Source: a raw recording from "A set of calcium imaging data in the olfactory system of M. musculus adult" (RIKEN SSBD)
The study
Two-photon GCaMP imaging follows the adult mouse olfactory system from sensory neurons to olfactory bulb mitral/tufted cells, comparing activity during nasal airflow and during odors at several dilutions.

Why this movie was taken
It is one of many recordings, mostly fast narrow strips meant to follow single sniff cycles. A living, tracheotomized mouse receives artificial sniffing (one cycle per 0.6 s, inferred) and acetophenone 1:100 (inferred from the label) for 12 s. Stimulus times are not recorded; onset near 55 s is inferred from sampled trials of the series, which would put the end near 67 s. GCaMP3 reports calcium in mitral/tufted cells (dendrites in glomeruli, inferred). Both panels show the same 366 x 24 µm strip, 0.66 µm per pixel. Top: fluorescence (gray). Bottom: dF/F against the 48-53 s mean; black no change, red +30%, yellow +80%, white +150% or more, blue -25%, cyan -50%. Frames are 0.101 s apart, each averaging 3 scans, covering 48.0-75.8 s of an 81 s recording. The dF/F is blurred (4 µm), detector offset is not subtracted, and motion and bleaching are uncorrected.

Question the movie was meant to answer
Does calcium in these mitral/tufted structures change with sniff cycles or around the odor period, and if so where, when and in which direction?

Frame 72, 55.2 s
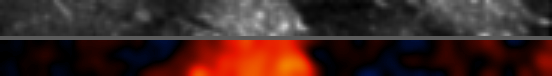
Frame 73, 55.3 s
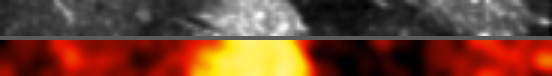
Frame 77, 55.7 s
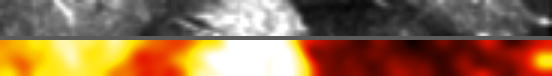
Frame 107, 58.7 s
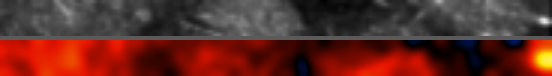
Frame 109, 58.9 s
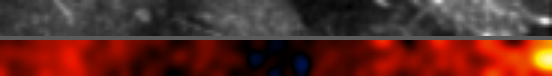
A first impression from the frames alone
After-suppression does not scale with the size of the odor response. The dimmer stretch reaches about 90% yet returns only to about baseline near 67.6 s. The far tuft, with pulses of only 30-40%, falls 20-25% below baseline, as deep as the middle tuft after its >150% burst. Simple after-hyperpolarization or calcium load predicts a graded order, which is not seen. One idea (inference) is that the deficit reflects how much airflow-driven or spontaneous activity a glomerulus had to lose: the far and middle tufts were active before odor, while the dimmer stretch had only a faint ripple. A dose-like test of that idea seems possible within this dataset.

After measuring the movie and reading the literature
After-odor dip tracks prior activity, not response size
In one strip of mouse olfactory bulb, four repeated trials showed that three glomeruli and one bright spot did not dip below their starting brightness in proportion to their odor response; the dip was instead deepest where signals had fluctuated most before the odor, which is a correlation with an untested cause.

Untested first: no other field, odor strength or airflow-off recording could be opened, so the cause of the dips is not shown, and everything below rests on three glomeruli and one bright spot in one strip over four trials.

If a dip after odor were simply the price of a strong response, bigger responders should dip more. In 4 of 4 trials they do not. The dimmer stretch peaks about twice as high as the far glomerulus (+93% vs +42% in the main colour panel) and, in the main movie, carries the same absolute load, yet dips about five times less or more in every trial. The edge spot carries the largest load; once its slow decay is over it dips only 4-8%.

Two details of the first reading fail. Far is shallower than middle in 4 of 4 trials. Middle's deficit begins about four seconds into the odor, not after it. The two dips may have different causes.

The idea that a glomerulus can lose only what it had is partly supported. Ranking the four structures by pre-odor fluctuation reproduces the ranking of their dips in 4 of 4 trials (rho 0.8-1.0), while peak and load do not (-0.4 to 0.4). Over 48 non-independent tiles the link holds with brightness and peak held constant (0.65-0.78), and load adds nothing once activity is included. It holds inside 2 of 3 glomeruli, not inside the dimmer one. Middle settles to one level, varying 1% across trials that start 7.5% apart.

Against it: across the four trials of a single structure, fluctuation orders the dips only in far. Far and dimmer show no unusually constant level. Middle's constant level is reached during odor. It lies well below the pre-odor troughs, so steady activity must also have been lost, or something else lowers it.

Could processing have produced this? The colour panel's unsubtracted offset shrinks dF/F but not the order; absolute dF gives the same order. Saturation lowers the middle peak only; nothing is clipped at black. Averaging three scans leaves ten frames per second, enough for the 0.6 s sniff. The short excerpt matters more: a 7 s baseline samples slow waves poorly, which inflates middle's baseline variation and partly forces its dip to follow it. The narrow strip leaves too few glomeruli. Lateral drift is small; focus and blood flow are untested.

The nearest opened paper (PMC13066794) reports long inverted after-odor activity in mouse glomeruli; another (PMC8059884) ties suppression to lost drive. What remains new is the link to pre-odor activity rather than response size. The probable source paper (Iwata et al. 2017, inferred) was not readable.

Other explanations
(a) After-hyperpolarization or calcium load alone, about 10%. Against: similar load in dimmer and far, about 5-fold or more different dip; spot has the largest load and a 4-8% dip. For: raw absolute load correlates over tiles (0.58-0.78), but not once activity is held constant. Cell-specific gain not excluded.

(b) Different causes per glomerulus, about 25% as the sole reason for the order (likelier as the reason activity stops): receptor-input adaptation or block in middle, an offset effect in far. For: different timing and recovery, 4 of 4 trials. Untested: no sensory-input movie could be opened.

(c) Lateral inhibition aimed at middle and far, about 10%. Untested. A patch at 360-420 px stays raised until about 69 s while far dips, so timing permits it.

(d) Detector offset, bleaching, lateral motion, clipping, about 3% for the ordering. Axial focus and blood flow about 2%, untested.

(e) Local indicator/neuropil fraction, about 5%. For: F0 correlates with undershoot (0.60-0.63 over tiles; 0.55-0.69 inside middle and far). Against: activity survives partialling F0 and peak, and dimmer has the larger dF/F than far.

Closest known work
NEAREST OPENED: PMC13066794 (passages), awake Thy1-GCaMP6f M/T glomeruli; after odor, population activity is anticorrelated with the odor response and lasts seconds. Same: long after-odor depression of M/T glomeruli. Differs: an inverted pattern suggests (my inference) that strong responders dip most, which the dimmer stretch and spot do not; no link to pre-odor activity in the passages read. Left as new: the within-strip link of dip to pre-odor fluctuation rather than peak, and one glomerulus with a constant low level.

PMC8059884 (opened): M/T calcium suppression usually goes with glutamate drive falling below baseline; receptor adaptation, receptor inhibition or loss of external-tufted drive proposed. Same mechanism class; no pre-odor regression seen.

PMC11908152 (opened): excitation and suppression against concentration in M/T glomeruli, explained by inhibition. PMC4672005 (opened): M/T responses change with adaptation. PMC7378796 (opened): baseline sniff-locking differs between mitral and tufted cells. PMC3610170 (opened): M/T habituation, nothing on a floor found. PMC4585128 (opened, searched words absent): abstract reports habituation from reduced peripheral input.

Not opened, abstracts only: PMC3166066 (source of spontaneous bulb activity); PMC5676773 (fly odor inhibition by reducing constitutive receptor activity).

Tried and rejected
Rejected: detector offset, clipping, saturation (which only lowers the middle peak), bleaching and lateral drift as causes of the ordering. Rejected: 'far as deep as middle' (0 of 4) and middle as an after-odor dip (0 of 4). Rejected: sniff ripple alone as predictor. Peak as predictor: weak over tiles (0.14-0.35), about zero in middle, negative in far. Went against my reading: trial-by-trial fluctuation predicts dip only in far (n=4 trials); no special floor in far or dimmer; the within-dimmer link is absent; absolute load correlates before activity is partialled. My earlier statement that the spot has no dip was too strong: it was still decaying, and later dips 4-8%. Checks failed and were rerun as a check.

